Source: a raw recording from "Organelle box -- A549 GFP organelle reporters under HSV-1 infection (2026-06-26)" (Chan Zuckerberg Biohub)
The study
Live A549 human lung adenocarcinoma cells, each well carrying one GFP-tagged organelle marker, are filmed uninfected or with mCherry-tagged herpes simplex virus 1 (HSV-1) at MOI 3, on a spinning-disk confocal.

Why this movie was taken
It is one field of many in a collection pairing organelle reporters with infection; nobody chose it for what it shows. This is infected well B2; other fields with this marker come from wells B2 and C2 (infected) and A2 (uninfected), with the same layout and fixed contrast. Top left: GFP-tagged H2BC21, a chromatin marker, as a maximum projection that may not span the cells' whole depth. Top right: label-free phase, one plane. Bottom left: the virus's mCherry, which fills infected cells, one plane. Bottom right: Hoechst (DNA), one plane. There are 7 frames, at 0, 3, 6, 9, 12, 15 and 18 h after virus was added; 0.352 µm per pixel. Cells can move, divide or detach unseen between frames. Fluorescence is shown with gamma 0.7 and the brightest parts can saturate; bleaching, drift and focus are uncorrected.

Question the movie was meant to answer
No specific question is stated; in general, do chromatin, DNA stain, cell shape and viral mCherry signal change over 18 h after HSV-1 is added, and if so when and in which cells?

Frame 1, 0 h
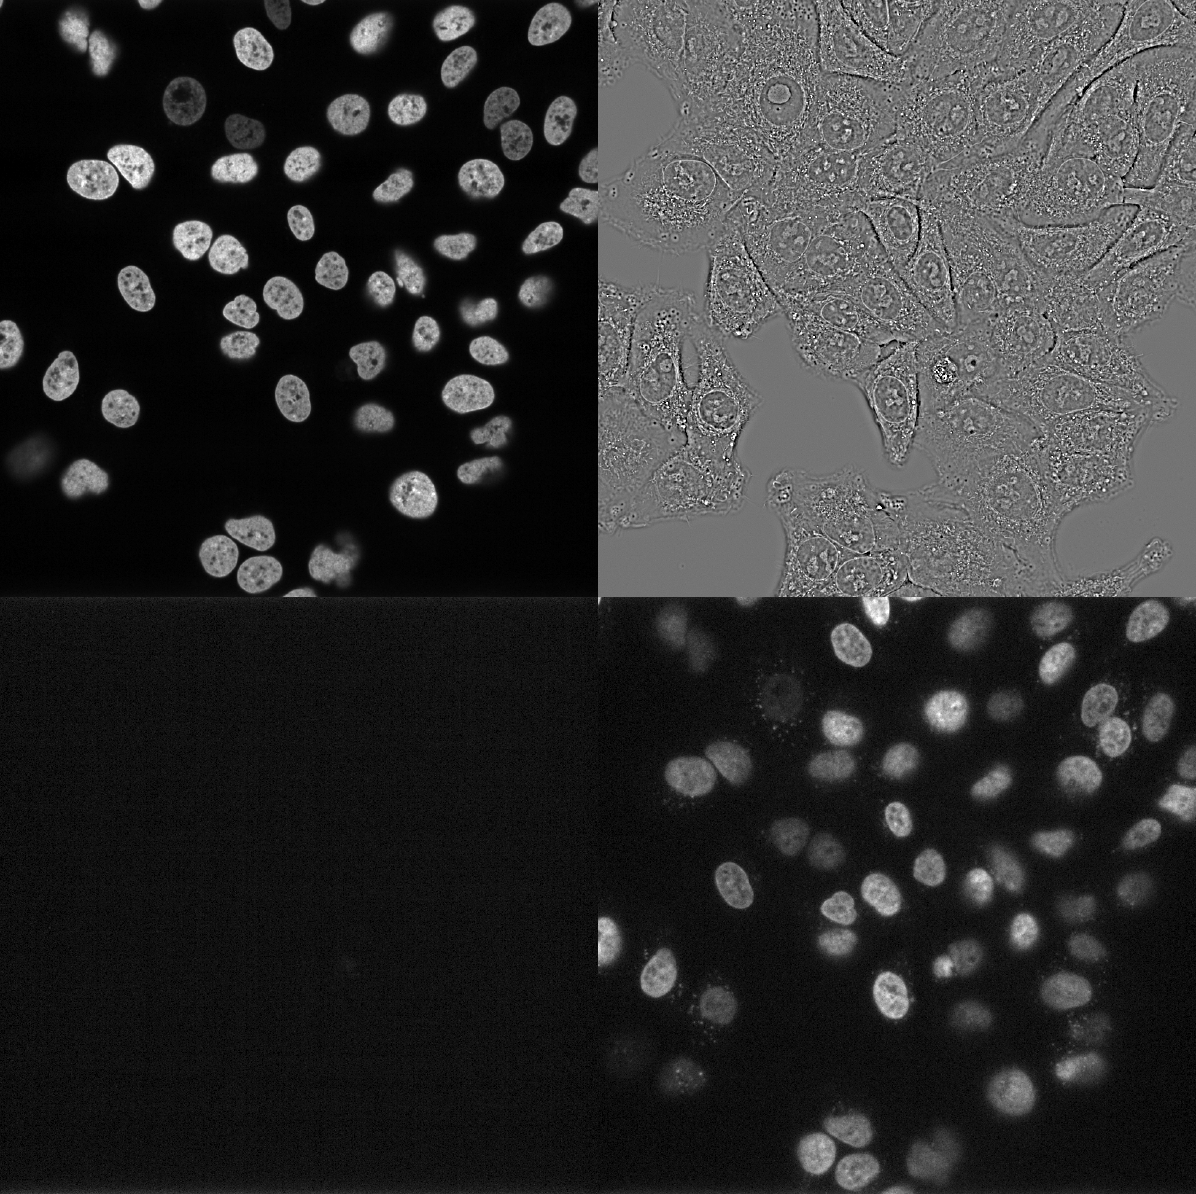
These A549 cells are in interphase and show no sign yet of viral gene expression. They lie flat in epithelial islands with open edges where neighbours are missing. H2BC21-GFP is a histone H2B built into nucleosomes, so it maps the host chromatin. It forms a fine mesh with a denser rim under the nuclear envelope, and it leaves dark holes where phase shows nucleoli. Lobed nuclei and uneven reporter levels suggest the usual variability of a tumour line. One large, dim nucleus has a single big round nucleolus. I see no clear mitotic figures.

Hoechst marks the same nuclei, though its single plane makes some look fainter. Puncta around a few nuclei could be dye in lysosomes or cytoplasmic DNA. A compact Hoechst-bright body with little H2B, granular in phase, is probably a dead-cell remnant; the barely detectable mCherry there is more likely autofluorescence than infection.

In other work, HSV-1 capsids dock at nuclear pores and release DNA into the nucleus, where replication compartments grow, push host chromatin to the edge and disrupt nucleoli. At MOI 3, random (Poisson) delivery would reach about 95% of cells, probably not in synchrony. The film tests whether chromatin remodelling follows mCherry, cell by cell.

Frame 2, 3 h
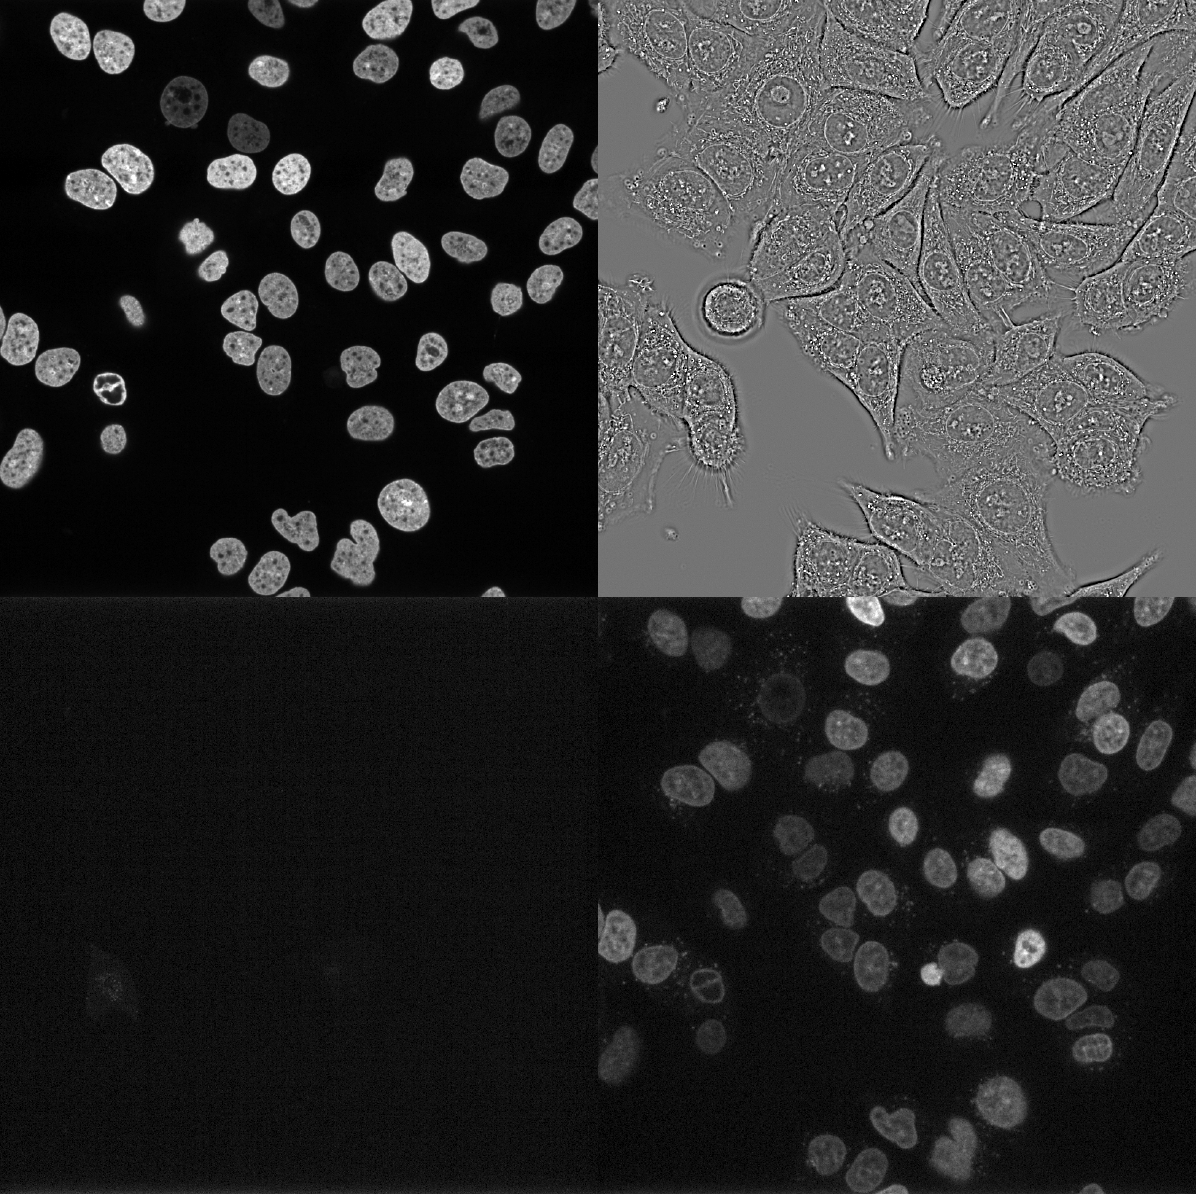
The first cell has visibly entered productive infection, and its chromatin is already remodelled. One cell at the edge of the left-hand island now has faint mCherry, with fine grains concentrated over the nucleus, and its nucleus alone shows H2BC21 squeezed into a bright rim with a bar crossing two dark chambers. Hoechst shows the same layout, so DNA as well as the histone reporter has moved. The chambers are probably viral replication compartments displacing host chromatin; the intact oval outline argues against mitosis or apoptotic fragmentation.

Nearby, a spread cell has rounded up. Its nucleus is small, with neither condensed chromosomes nor detectable mCherry, so early infection or simple detachment is possible. Several cells have pulled in, leaving retraction fibres, and a pair of nuclei in the central island has shrunk. The area covered by cells falls from about 84% to 80%, whereas uninfected cells spread over the same interval, so this contraction is probably an early response to the virus in cells that do not yet show mCherry.

Elsewhere, small chromatin holes look clearer, but sharper focus could explain that. The faint mCherry at the Hoechst-bright remnant persists without rising, consistent with autofluorescence.

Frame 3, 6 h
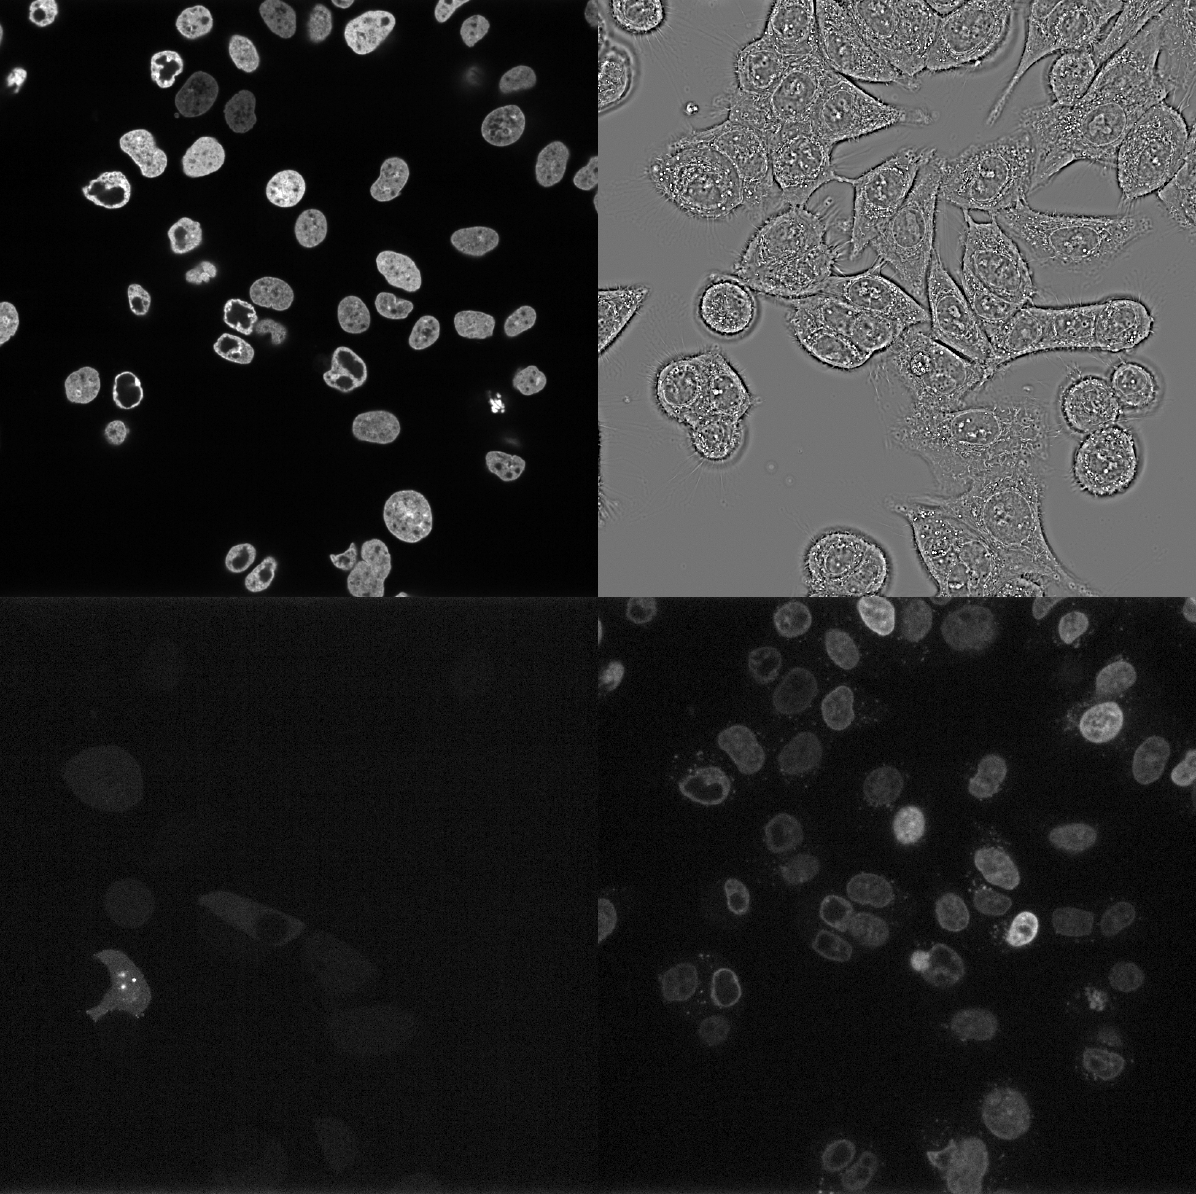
Infection has gone from one visible cell to a scattered group, at very different stages. About a dozen nuclei now hold one or more H2BC21-poor chambers with chromatin pressed outward, and Hoechst shows the same rims in the clearest ones. In the first infected cell the bar has gone, leaving one large chamber inside a thin shell. This fits small replication compartments enlarging and merging, as seen in other HSV-1-infected cells [PMC6832731]. That cell has the strongest mCherry, and the fine grains over its nucleus have given way to a few larger puncta of unknown nature.

The cell that was round at 3 h now has faint mCherry and a chambered nucleus, so its rounding was probably early infection. mCherry and remodelling are not locked together: several chambered nuclei sit in cells with barely any signal, while one faintly positive spread cell keeps a nearly even nucleus.

Islands have loosened as cells contract and round, and cell cover has dropped to about two thirds of the field, while uninfected islands keep spreading; viral disruption of adhesion and cytoskeleton is the likely cause. One rounded cell has bright chromatin clumps in a rosette like those of mitotic cells in uninfected fields, so it is probably in early mitosis, though dying is not excluded. Many nuclei remain unchanged, so the infection is not synchronous.

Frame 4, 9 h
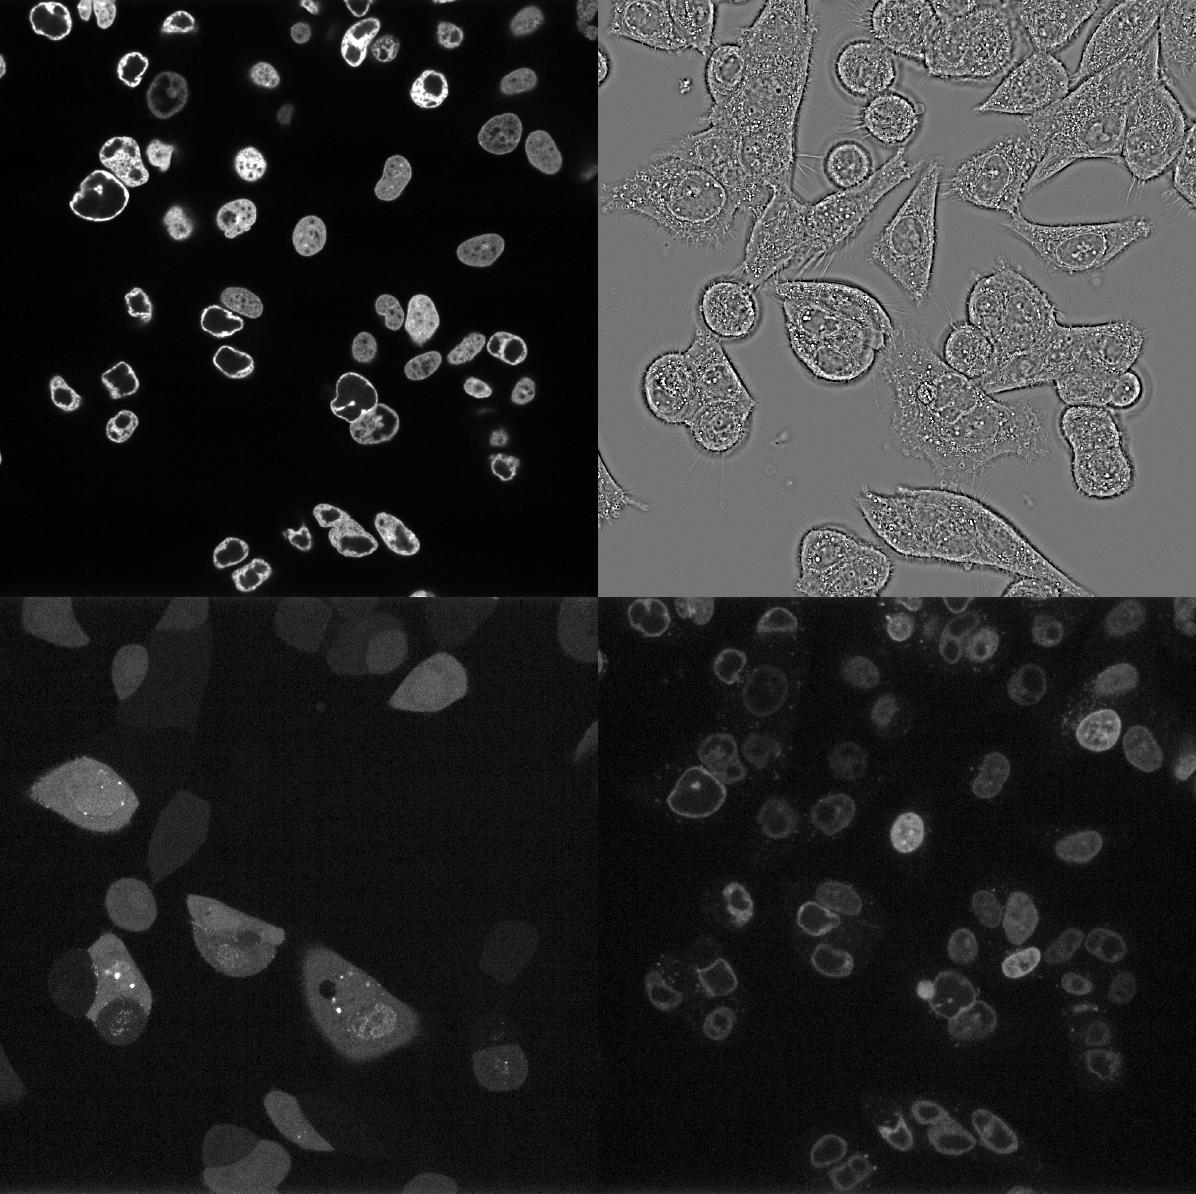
Infection has moved from scattered cells to much of the field, and two neighbouring infected cells appear to have fused. At 6 h they were separate, each faintly mCherry-positive with an unlabelled gap between them. Now one continuous mCherry-filled body holds both nuclei pressed together, and phase shows no border between them. HSV-1 fusion glycoproteins on the cell surface can join cells this way [PMC8472851]; close overlap is a weaker alternative. Sharp mCherry steps between other neighbours show that fusion is not general.

The most advanced nuclei are becoming swollen, nearly hollow shells. In a spread cell above the first infected one, and in the upper nucleus of the fused pair, H2BC21 and Hoechst outline a wider nucleus with a thin rim and a small chromatin remnant inside. Merging replication compartments probably drive this expansion, which is known in HSV-1 infection [PMC6832731].

Puncta persist in the first infected cell, and some nuclei show granular mCherry of unknown nature. Chromatin change can still run ahead of the reporter: nuclei near the lower edge have new chambers with almost no mCherry. Rounding has spread among the upper cells, yet the swollen-nucleus cell stays flat, so remodelling does not require rounding. Many nuclei toward the right remain even and mCherry-negative, either uninfected or lagging. The clumped chromatin seen at 6 h is gone, but its fate cannot be traced.

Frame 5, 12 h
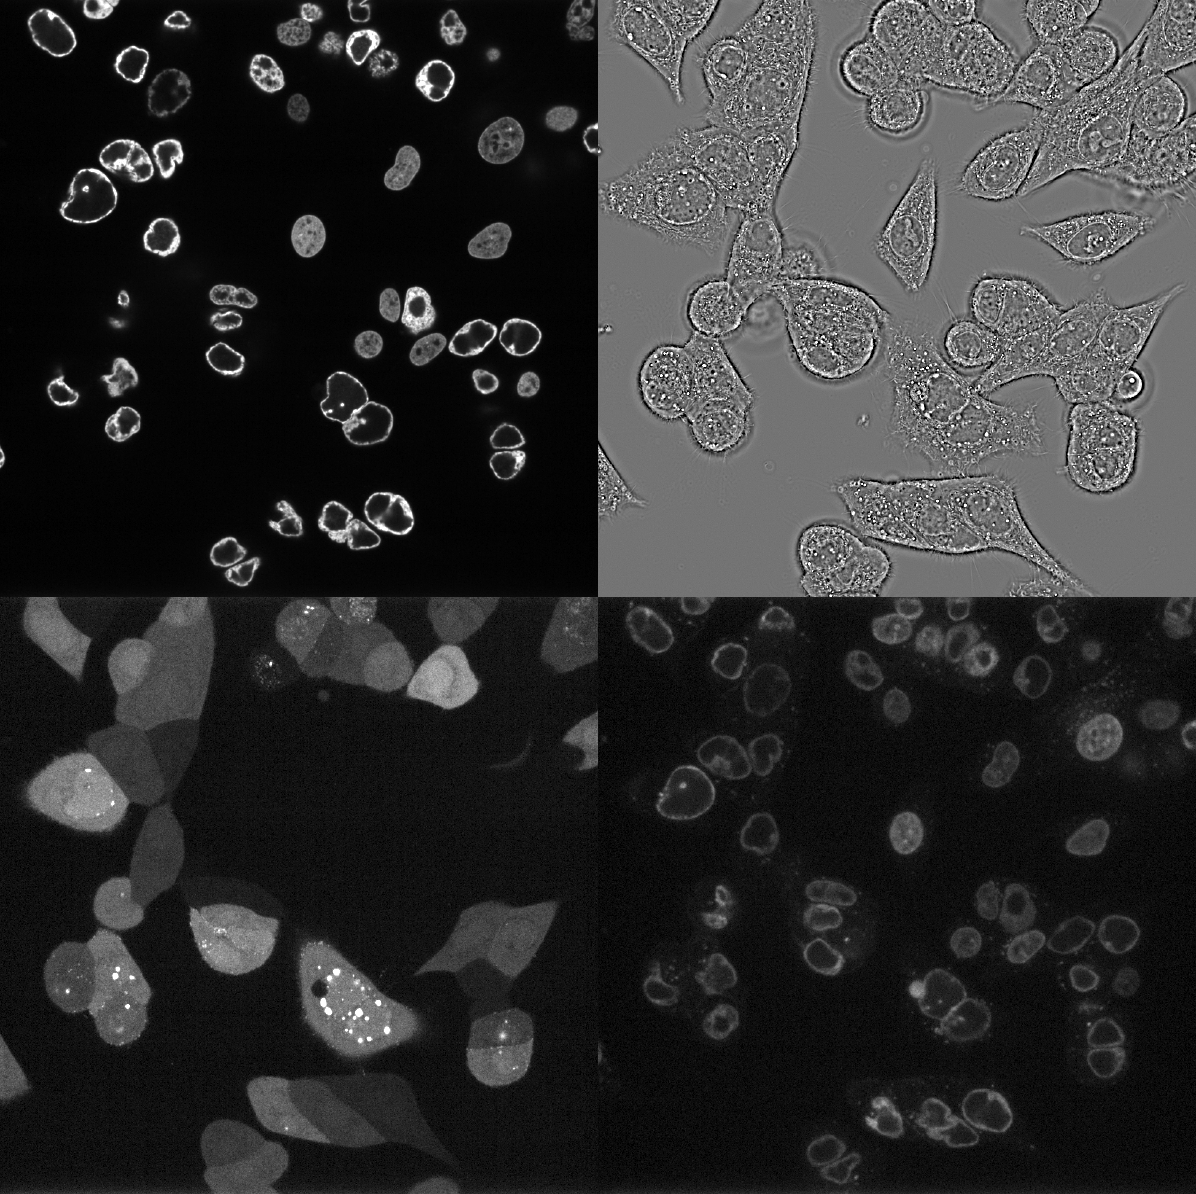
Infection is advancing in cells already committed and recruiting laggards. In the central fused cell, one nucleus was hollow at 9 h, and its partner has since cleared most of its clumped chromatin and become a thin H2BC21 rim, so the two are converging in their shared cytoplasm. Large mCherry puncta have multiplied over both nuclei; they may be protein aggregates or viral assemblies, but one plane cannot say whether they are intranuclear.

In the right-hand island, two neighbouring nuclei, one chambered and one mottled at 9 h, have swollen into shells, and mCherry has since risen around them. So some nuclei there that looked even at 6 h were lagging rather than uninfected. A bright nucleus beside them has a new dark centre without detectable mCherry, probably an early compartment.

Among the contracted cells at left, the first infected cell's shell has folded, but Hoechst still outlines a whole nucleus, so this is deformation rather than collapse. In the rounded cell above it, H2BC21 and Hoechst are reduced to two small pieces, suggesting late nuclear breakup, although a tall cell's nucleus may also lie partly outside the imaged depth. Several spread cells, including the lone spindle cell, keep even chromatin and no detectable mCherry.

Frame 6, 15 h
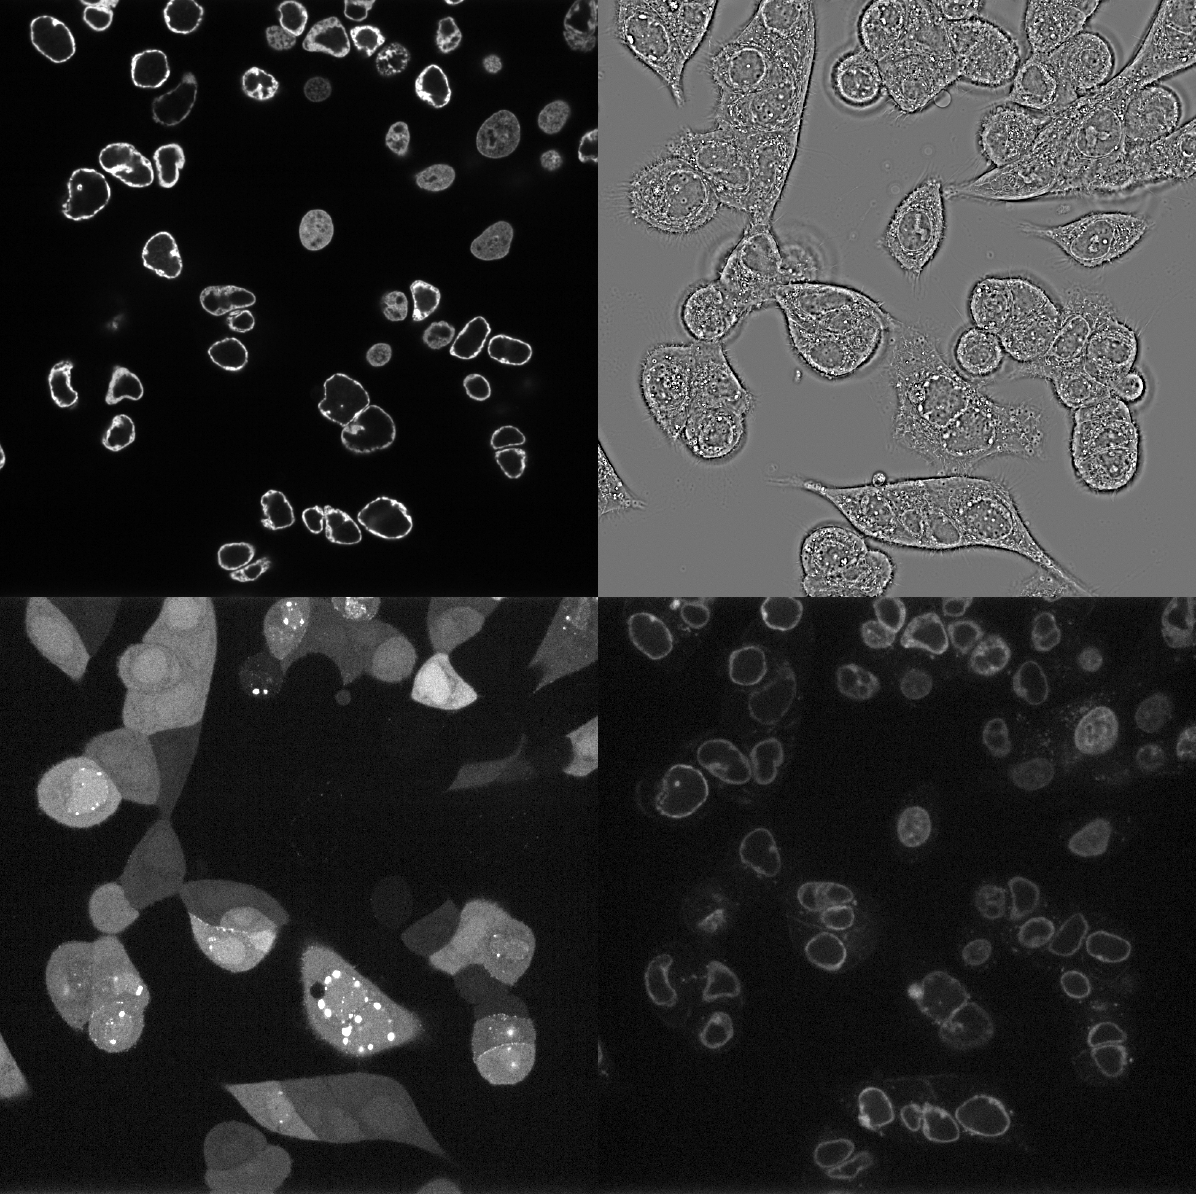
More infected nuclei are reaching the hollow-shell state, and in several cells contraction follows chromatin clearance. The upper left spread cell that stayed flat while its nucleus swelled has rounded up, and its notched shell has shrunk in outline from about 310 to 255 µm². The right-hand pair of shell nuclei shows the same order: their cells have drawn in as mCherry rose. Along the lower edge, clumped nuclei have opened into thin H2BC21 rims, probably as replication compartments merged.

Laggards are still entering. In the right-hand island, the nucleus that gained a dark centre is now a shell, yet its cell has no detectable mCherry, while mottled neighbours have faint mCherry. So complete chromatin clearance does not require the reporter to be visible.

The central fused cell has plateaued, with similar puncta and hollow nuclei. The folded left nucleus is now a smoother shell. The fragmented one has nearly lost H2BC21 while its cell stays intact and mCherry-positive, though focus or imaging depth could contribute. The lone spindle cell has shortened and keeps even chromatin and no cytoplasmic mCherry, but sparse mCherry dots have appeared along its outline and along that of a second isolated cell with even chromatin. They may be virus particles or infected-cell debris on the surface.

